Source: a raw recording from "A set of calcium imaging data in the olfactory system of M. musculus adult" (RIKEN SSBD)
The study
Two-photon GCaMP imaging in living adult mice of sensory neuron cell bodies, their axon terminals in glomeruli, and mitral/tufted cells, comparing activity during nasal airflow (natural breathing, artificial sniffing or continuous flow) and during odors at several dilutions.

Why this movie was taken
It is one of many recordings, not selected for its content. A tracheotomized mouse gets artificial sniffing (one cycle per 0.6 s, inferred) and "Hex" (hexanoic acid or hexanal, 1:100, read from the file label) for 12 s. GCaMP3 is in mitral/tufted cells, probably dendrites in glomeruli (inferred). Both panels show the same 453 x 24 µm strip, 0.66 µm per pixel. Top: fluorescence in gray. Bottom: dF/F against the 48-53 s mean; black no change, red +30%, yellow +80%, white +150% or more, blue -25%, cyan -50%. There are 272 frames, 0.103 s apart, each the mean of 3 scans, covering 48.0-75.8 s of an 81 s recording. Odor onset near 55 s (so offset near 67 s) is inferred from signals in sampled trials, not recorded; there is no breathing trace. The dF/F is blurred (4 µm) and the detector offset is not subtracted; motion and bleaching are uncorrected, so shifts or drift may look like signal.

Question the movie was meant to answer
Does fluorescence in this strip change around the odor period or with the sniff cycle, and if so where, when and in which direction?

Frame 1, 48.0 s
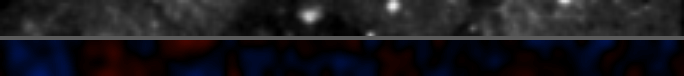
Mitral and tufted cells of the olfactory bulb are idling here under artificial sniffing, about 7 s before the inferred odor onset. These are the bulb's output neurons. Each mitral cell, and most tufted cells, sends one apical dendrite into a single glomerulus, where its tuft receives glutamate from sensory axons that share one odorant receptor. Local periglomerular and short-axon cells can damp that input, so an odor may either excite or suppress a given glomerulus. Sensory neurons also respond to airflow itself, so sniffing alone can impose a rhythm. GCaMP3 reports the resulting calcium, slower than individual spikes.

The dim, granular zones flanking a darker stretch are probably dendritic neuropil of neighboring glomeruli, with the dark stretch a gap between them. The few compact bright spots, roughly 8 to 12 µm across, could be tufted cell bodies or thick dendrites; their brightness may reflect indicator content as much as resting calcium.

Calcium sits near its baseline mean throughout: only weak, patchy increases and decreases appear, and no glomerulus-sized region stands out strongly. These patches could be sniff-phase activity, noise or slight tissue motion, which one frame cannot separate. The test is whether hexanoic acid or hexanal shifts particular regions up or down, beyond any sniff rhythm.

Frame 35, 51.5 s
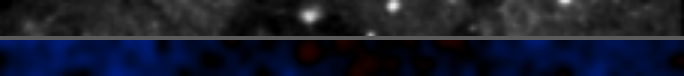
Still before the inferred odor onset, mitral and tufted dendrites in both flanks are already pulsing with the artificial sniff. In the flank farthest from the compact spots, calcium climbs to about 5-8% above its mean and falls about as far below it once every 0.60 s. The opposite flank does the same at about 4-6%, peaking within roughly 30 ms of the first. The low values at 50.9 and 51.5 s are successive troughs of this cycle rather than a slow sag. The outermost edge, beyond the first flank, pulses about 50 ms later.

Separate, probably glomerular zones rising together fit a common drive rather than one receptor's channel. Airflow is the likely source: sensory neurons respond mechanically to air intake, and mitral/tufted cells lock to the sniff without odor [PMC5179112, PMC7378796]. The dark gap and the neuropil between the spots show little of the rhythm, so the drive is uneven. The compact spots neither shift nor brighten with the cycle, which argues against tissue movement as its cause. This resting rhythm is what any odor response must exceed.

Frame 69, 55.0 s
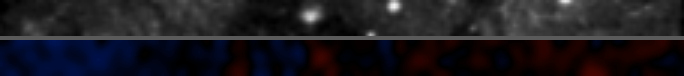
Mitral/tufted dendrites show no clear odor response by the inferred onset; both flanks keep following the sniff together. The flank farthest from the compact spots still swings between about 6% above and 8% below its mean every 0.6 s, and the opposite flank still peaks within about 30 ms of it, so one common drive, probably airflow, remains the simplest account. At 55.0 s the first flank is near a trough while the opposite flank, falling slightly later, is still just above its mean.

The dim neuropil between the spots, about 75 µm wide, is probably part of another glomerulus, so the earlier "gap" was drawn too broadly. Its calcium usually varies by only 1-2%, but it rises to about 8% near 54.2 s, together with a flank pulse, and then fades. It may receive weak sniff-driven input that only occasionally becomes visible.

The opposite flank's latest pulse, about 12% at 54.8 s, is its largest so far. A single pulse that falls back within 0.2 s could be ordinary variation; an early odor response would have to persist and grow over the next sniff.

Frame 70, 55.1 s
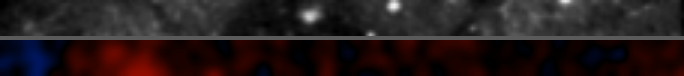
Mitral/tufted dendrites in the flank farthest from the compact spots have abruptly begun an unusually steep rise. Over about 0.1 s, a zone roughly 65 µm wide, about the size of a glomerulus or part of one, goes from about 4% below its mean to about 9% above it, reaching 15-17% in its strongest part. The step of 13% in one frame exceeds every resting step of this zone, at most 8%. The spots hold position, arguing against a sideways shift. The speed suits a synchronous burst of sensory input driving many tufts of one glomerulus.

The outermost 30-35 µm or so stays about 5% low. It normally pulses slightly later than its neighbor, so this fits its resting rhythm and need not mean inhibition. Elsewhere calcium is only faintly and patchily raised; the opposite flank, whose last resting pulse was large, stays near its mean.

The rise starts when the next sniff pulse is due, so it could be the first odor-laden sniff or a strong airflow pulse. Its height barely passes the resting peaks; growth and persistence would favor odor.

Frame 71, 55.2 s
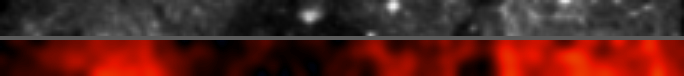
Mitral/tufted dendrites of the opposite flank have now joined the response, about one frame after the first zone and slightly more strongly. Over 0.1 s, roughly 120 µm of neuropil there goes from near its mean to about 20-35% above it, at least twice its largest resting sniff pulse. The rise stops abruptly at the inner border, probably a glomerular edge, and the width may span more than one glomerulus. The first zone has grown to about 24% on average, while neuropil between the spots rises less, to about 13%, and much of the dark gap stays near baseline.

Before odor these two flanks rose nearly together with each sniff, so the stagger is new. It would fit glomeruli whose receptors or local inhibition give different odor latencies, though 0.1 s sampling leaves the lag coarse. The regional pattern and steady spots argue against motion. The outermost edge has recovered to slightly above its mean, in keeping with its usual later timing. Odor now seems likely, because no airflow pulse in this recording came close, but later sniffs must confirm it.

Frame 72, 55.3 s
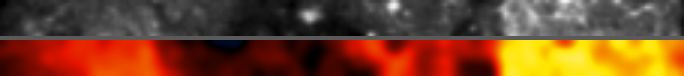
Mitral/tufted dendrites in the flank that joined second now dominate the response, overtaking the zone that started first. Over 0.1 s their signal roughly triples, from about 25-28% to about 70-80% above the mean, above 90% in places, and fine, probably dendritic strands brighten in the raw fluorescence. The first zone climbs only to about 37%, so starting earliest did not mean responding most. Probably the later glomerulus receives stronger receptor input or less inhibition, though GCaMP3's slow rise means some of this growth may reflect calcium entry that began a frame earlier.

The inner border stays sharp while the dark gap stays low, as expected if each glomerulus has its own input. Weaker patches toward the flank's outer end could mark a second glomerulus or uneven tuft density. At the opposite extreme, the outermost edge now rises to about 15%, supporting later, weaker recruitment rather than inhibition. This is several times the largest resting sniff pulse, strongly favoring odor, but later sniffs must still confirm it.

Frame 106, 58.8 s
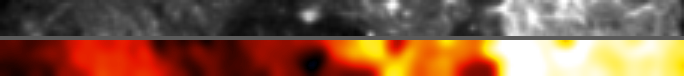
Mitral/tufted dendrites now sustain the response for 3.5 s, about six sniffs, which strongly favors odor over an airflow transient, since resting sniff pulses stayed near 5-12%. The strongest flank passes 150% above its mean by about 55.6 s; its raw fluorescence, less limited by the display, suggests a peak near 190-200% at 56.0 s, then a decline, with the outer half sagging first. Neuropil between the spots also proves a clear responder, near 60% by 56.0 s.

The odor response is itself rhythmic. The first zone peaks near 48% at 55.9 s and then beats between about 17% and 40% with every sniff, the outermost edge between about 5% and 20%, and the middle neuropil between about 42% and 70%. Each inhalation probably delivers a fresh pulse of input. The strongest flank pulses too, but by 58 s its peaks trail the first zone's by about 0.2 s; before odor they nearly coincided. Strong drive may delay or prolong its firing, or recruit inhibition that reshapes each pulse.

The brightest isolated spot stays near its mean, so if it is a tufted cell, it probably belongs to an unrecruited glomerulus; its bright resting signal could also mask a small response.

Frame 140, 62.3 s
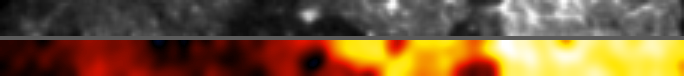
Mitral/tufted dendrites keep responding about 7 s into the inferred odor period, with each glomerular zone pulsing on its own slow trend. The first zone fades little: its sniff peaks go from about 39% to 31-34%, its troughs from about 16% to 12-14%. The strongest flank declines more: its inner part, near the display limit until about 60 s, now swings between about 105% and 130%, and its outer half between about 90% and 110%. Neuropil between the spots instead creeps upward, its peaks growing from about 70% to 80% or slightly more.

Opposite trends argue against odor supply running down uniformly or the whole strip bleaching. More likely, each glomerulus balances receptor adaptation against local inhibition differently; these frames cannot separate the two.

Timing shifts as well. The middle neuropil peaks about 70 ms after the first zone, but the strongest flank now lags it by about 0.26-0.28 s, close to half a sniff, with pulses growing as its mean falls. Delayed firing or inhibition timed to each inhalation could produce this. Neuropil just inside the first zone holds only about 10% above its mean, weakly recruited rather than suppressed.

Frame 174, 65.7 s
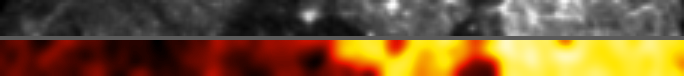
Mitral/tufted dendrites hold a steady, sniff-driven odor response in every recruited zone about 1.3 s before the inferred offset. The first zone has weakened but not dropped out: its peaks decline from about 31% to 24-27% and its troughs stay near 8-12%, so a low value such as the one at 65.7 s is only the bottom of a pulse. Receptor adaptation or local inhibition has probably trimmed this weaker input.

The strongest flank keeps declining: its inner part, swinging between about 95% and 127% at the start, reaches only about 70-110% by 65.5 s, and its outer half about 65-93%. Its pulses now run almost exactly opposite to the first zone's, lagging by about 0.3 s, half a sniff. Before odor the two rose together, so this glomerulus has changed its timing, perhaps through delayed firing or inhibition that cuts calcium at each inhalation.

Neuropil between the spots is still rising slightly, swinging between about 60% and 90%, so sustained output does not require the largest response. The brightest isolated spot stays within a few percent of its mean, too little to call suppression.

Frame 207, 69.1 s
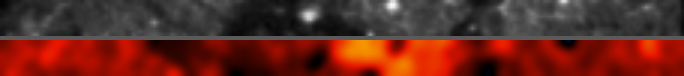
Mitral/tufted dendrites are losing their odor drive, in different ways in different glomeruli. Neuropil between the spots changes first: its sniff pulses, which swung between about 62% and 86%, vanish after 67.1 s, leaving a smooth level near 70% that fades to about 38% by 69.1 s. The strongest flank keeps pulsing as it falls, with peaks near 100% at 67.6 s, 64% at 68.2 s and 43% at 68.8 s, and about 16-20% at 69.1 s. Both fit odor offset near 67 s. The middle's slow fade suggests that its sensory neurons or tufts keep firing after rhythmic delivery stops, perhaps on lingering odor.

Neuropil just inside the first zone does the reverse. Near 10% during odor, it climbs from 67.1 s to about 30% at 67.8 s and fades to about 12% by 69.1 s, without a strong sniff rhythm. That suggests an off-response, perhaps release from inhibition by the strongly driven glomeruli. The first zone itself shows none: its pulses continue between about 7-11% and 22-26%, much as before. The outermost edge pulses somewhat higher, to about 22%.

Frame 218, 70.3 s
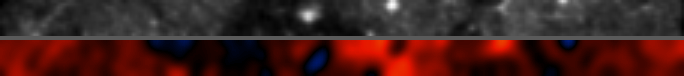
Mitral/tufted dendrites in the strongest flank continue to pulse while their calcium falls. They rebound to about 37% at 69.35 s, drop to about 10-15% by 69.7 s, recover to about 23-26% at 70.0 s, then sink to about 7-12%. Peaks and troughs both recur at about the sniff period of 0.6 s, so sniff-driven input persists after odor. The first zone runs nearly opposite, low at 69.4 and 70.0 s and higher at 69.65 and 70.3 s, with pulses shrinking from about 20% to 9%.

Before odor these zones peaked almost together, so the opposition is not a fixed preference for different sniff phases. The flank's half-cycle delay, acquired during odor, has outlasted it; lingering odor, altered input timing or sniff-locked inhibition could maintain it. A rhythmic focus tilt is unlikely, because it should not change phase with odor.

Neuropil between the spots falls fairly smoothly, from about 38% to 20%, suggesting a fading tonic drive that has lost the sniff-locking it had during odor. The inner neuropil has come down to within about 10% of baseline, with only one small patch below, so its rise at offset was transient.

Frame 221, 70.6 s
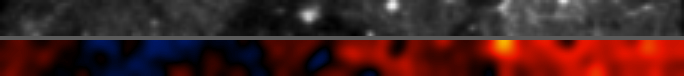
Mitral/tufted dendrites in the strongest flank fire another fast pulse about 3.5 s after the inferred odor offset. Their calcium bottoms out near 4-8% at 70.4 s, reaches about 11-16% at 70.5 s and about 25% by 70.6 s. A patch at the inner border reaches about 60%, and fine dendritic strands brighten too. A rise this quick and flank-wide suggests synchronous sensory input returning with a sniff, carrying residual odor or airflow drive on a low tonic level.

The first zone again runs opposite, falling from about 9% to about 3% below baseline. Its decline begins by 70.4 s, before the flank rises, so inhibition triggered by this pulse is an unlikely cause. The delayed timing that the flank acquired during odor explains the order better. The compact spots hold position, which argues against sideways movement.

Neuropil between the spots eases from about 20% to 13%, consistent with its fading, weakly phase-locked drive.

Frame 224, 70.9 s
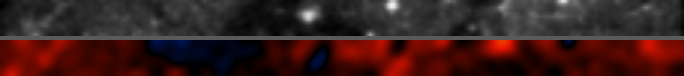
Mitral/tufted dendrites in the strongest flank are letting this pulse go, and the first zone is taking its turn. The flank holds near 21-25% at 70.7 s, then drops to about 13-16% at 70.8 s and 7-12% by 70.9 s. Counting from the 70.4 s trough, the cycle lasts at least 0.5 s, again fitting the inferred 0.6 s sniff. Input probably stops between sniffs. Calcium is cleared about as fast as GCaMP3 can report: its signal takes roughly 0.13 s to halve at body temperature, from a published comparison [PMC4630588].

The first zone climbs from just below baseline to about 7%, and its outermost edge to about 15%, while the inner neuropil stays near baseline. This alternation supports a lasting half-cycle offset between the zones, or rebound after inhibition. Neuropil between the spots holds near 11-13%, as a fading tonic drive would predict.

The inner-border patch falls more slowly, to about 35%, perhaps marking tufts with stronger or longer input.

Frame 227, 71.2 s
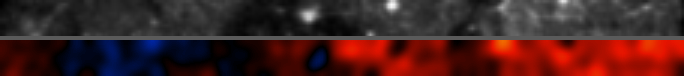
Mitral/tufted dendrites in the strongest flank have begun another pulse, still on the sniff schedule. Their calcium bottoms near 5-10% at 71.0 s, about 0.6 s after the 70.4 s trough, then climbs to about 22-25% by 71.2 s, with the inner-border patch near 45%. One trough-to-trough interval equal to the inferred sniff cycle favors renewed sniff-driven input, from airflow or residual odor, over random fluctuation.

The first zone again leads in the other direction: it drops toward baseline by 71.0 s, before the flank rises, then to about 5% below, nearly 10% at its lowest. The same order in two cycles supports a stable half-cycle offset over inhibition triggered by each flank pulse. The outermost edge stays near 18% until 71.0 s and falls only afterward, a lag that a simple rigid focus tilt would not readily explain.

Neuropil between the spots edges up to about 17%, so its drive may be weakly sniff-modulated rather than purely tonic.

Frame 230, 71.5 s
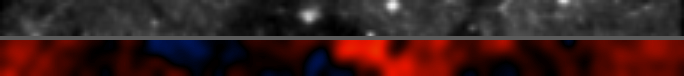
Mitral/tufted dendrites in the strongest flank are clearing the second pulse on the same schedule as the first. Their calcium peaks at 71.2 s, 0.6 s after the 70.6 s peak, then steps down to about 18-22%, 10-17% and finally 4-12% by 71.5 s. Peaks and troughs both repeat at the sniff period. This pulse is slightly smaller than the last, perhaps because residual odor is fading, though two pulses are too few to show a trend.

The first zone again takes its turn: it recovers from about 5% below baseline to about 3% above, and the outermost edge climbs to about 15%. The inner neuropil stays within a few percent of baseline and does not join the rhythm.

Neuropil between the spots stays near 14-19% as the flank empties, rising slightly at the end, so any sniff modulation there is small and out of step with the flank. A weak tonic drive fits best.

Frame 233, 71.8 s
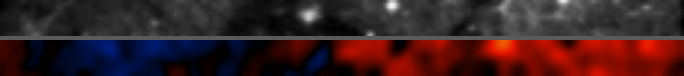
Mitral/tufted dendrites in the strongest flank begin a third sniff-timed pulse. Their calcium bottoms at roughly 4-10% at 71.6 s, again 0.6 s after the last trough, then reaches about 12-15% at 71.7 s and 18-19% by 71.8 s, with the inner-border patch near 45%. Three evenly spaced troughs make sniff-driven input the likely pacemaker. The flank's successive peaks now run about 25%, 23% and 18%, so the pulses are slowly shrinking. Fading residual odor is a natural cause; airflow alone could sustain a small remainder, since weaker pulses of the same period were present before odor.

The first zone again falls before the flank rises, reaching about 6% below baseline, while its outermost edge slips from about 13% at 71.6 s toward baseline. This repeated order favors a stable half-cycle offset. Rhythmic tissue movement is unlikely, because the compact spots neither shift nor brighten with the cycle.

Neuropil between the spots slips from about 21% to 14% while the flank rises, so it does not share the flank's timing.

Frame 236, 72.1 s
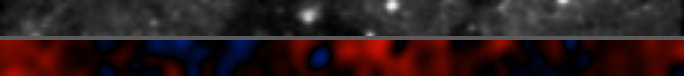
Mitral/tufted dendrites in the strongest flank let the third pulse go on the sniff schedule. Their calcium peaks at 71.8 s, 0.6 s after the last peak, then steps down to about 15%, 6-10% and finally 1-6% by 72.1 s, with small patches below baseline. At this same delay after the two earlier peaks the flank was higher, and the inner-border patch, about 35% in the first cycle, is now nearer 15%. Residual tonic drive is probably draining beneath the shrinking pulses.

The first zone recovers from about 6% below baseline to about 1-3% above as the flank falls, and its outermost edge climbs to about 14%; the half-cycle offset or release from inhibition both fit. The inner neuropil stays near or just below baseline, and neuropil between the spots eases to about 11%.

A steady deficit of about 6% at one edge of the brightest spot, with a similar gain opposite, reflects slight tissue drift since baseline: the two brightest spots lie about 0.8 µm from their pre-odor positions. Its constancy argues against a large sniff-locked sideways shift.

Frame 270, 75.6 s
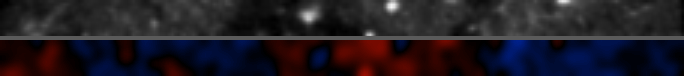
Mitral/tufted dendrites in the strongest flank are sinking below their resting calcium about 8.5 s after the inferred offset, but they keep pulsing with the sniff. Their peaks, 0.6 s apart, shrink from about 11-13% at 72.4-73.0 s to about 4% at 74.2-74.8 s and near baseline at 75.4 s, while their troughs deepen to about 7% below in the inner half. By 75.6 s the flank is again near a trough, the inner half lower than the outer. Residual odor drive has probably drained away, perhaps unmasking inhibition or an after-hyperpolarization; bleaching or slow focus drift could contribute.

The first zone still alternates with the flank, now from about baseline down to 8-9% below. Its outermost edge keeps swinging from just below baseline to about 10-13%, so it has not lost its drive, and uniform bleaching cannot explain the neighbors' deficit.

Neuropil between the spots has settled to about 6-12% above its mean, with one peak near 18% at 74.0 s. Prolonged weak firing could sustain this, but slight drift since baseline is a serious alternative.

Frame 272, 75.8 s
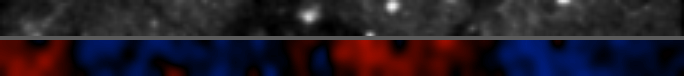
Mitral/tufted dendrites at the outermost edge, beyond the first zone, rise again, from about 4% to 11% above their mean within one frame, and hold there. A small patch of raw neuropil brightens with them. The rise comes close to the next expected peak of the edge's 0.6 s cycle, so sniff-driven input persists there.

The first zone makes a smaller sniff upswing that never clears its baseline: it touches about 1% below at 75.7 s, then slips to about 4% below while the edge still holds. It turns slightly before the edge and sits lower, supporting separate inputs, probably different glomeruli. The strongest flank stays low, about 8% below its mean in its inner half and 4% in its outer half, as expected opposite the first zone's peak. Such a short interval cannot separate lasting inhibition, an after-hyperpolarization and bleaching as causes of its low level.

Neuropil between the spots stays about 6-11% above its mean. The spots stay in place, so sideways motion is unlikely to explain the edge's rise, but slow focus drift could still underlie these lasting offsets.

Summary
Mitral and tufted cells receive odor input through dendritic tufts in glomeruli, where sensory axons excite them and local interneurons can limit that drive. GCaMP3 reports the resulting calcium in several, probably glomerular, zones of this strip. From 48 to 55.0 s both flanks pulsed together every 0.60 s, by about 4-8%, probably driven by airflow. At 55.1 s one zone rose steeply, and at 55.2 s the opposite flank followed, reaching about 70-80% by 55.3 s and roughly 190-200% at 56.0 s, judged from raw fluorescence above the 150% display limit. Neuropil between the compact spots reached about 60%.

Every recruited zone then beat with the sniff. The first zone's peaks declined from about 48% to 25%, the strongest flank fell to about 65-110%, and the middle neuropil crept up to peaks near 85-90%. Unequal receptor adaptation and local inhibition probably explain this. During odor the strongest flank's pulses also slipped by half a sniff relative to the first zone's. After 67.1 s the middle neuropil lost its rhythm and faded, the flank fell in shrinking pulses, and neuropil just inside the first zone rose briefly to about 30%. By 75.8 s the strongest flank and first zone lay about 4-8% below their means, and the middle 6-11% above.

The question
Answered for this strip, within limits. Fluorescence rises around the inferred odor period, widely but unequally from 55.1-55.3 s, and falls from about 67.1 s, the inner neuropil moving the other way. The dark gap gains only about 15%, and no zone is clearly suppressed during odor; mild undershoot follows it. Sniff modulation is present before, during and after odor at 0.60 s: clear in both flanks and the outer edge throughout, and in the middle neuropil mainly during odor. The flanks are in phase before odor and nearly opposite by its end and afterward. Three other trials of the same field show the same rhythm, onset order and phase change. The compact spots show no matching movement, but there is no breathing trace, so phase relative to inhalation is unknown. A drift of about 0.8 µm and some bleaching could underlie the late offsets, and odor timing is itself inferred.

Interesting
1. The strongest flank changes its sniff timing. Its lag behind the first zone grows from about 25 ms before odor to about 0.3 s, half a cycle, late in odor, and stays near opposite for the remaining 8 s. I am confident of the shift, which recurs in all four trials, but not of its cause: delayed or prolonged sensory firing, sniff-locked inhibition and lingering odor all fit. Recording airflow, imaging sensory axons and mitral/tufted dendrites, and blocking GABA receptors would separate them.

2. Neuropil just inside the first zone rises as odor ends. It goes from about 10% to 30% within 0.7 s of 67.1 s and fades in about 1.5 s, again in all four trials. I am fairly sure this is an off-response; release from inhibition is a guess. Varying odor duration with a photoionization detector, and silencing neighboring glomeruli, would test it. The middle neuropil's late fade is less reliable: it outlasted the flank by about 0.6 s here but not consistently in the other trials.

3. The first responder is among the weaker ones, yet it keeps beating throughout odor. Latency may be set separately from response strength. The order holds in four trials, though the lead is only about one frame. Faster imaging over several dilutions, in sensory axons and mitral/tufted dendrites, would show whether receptors or bulb circuits set the delay.

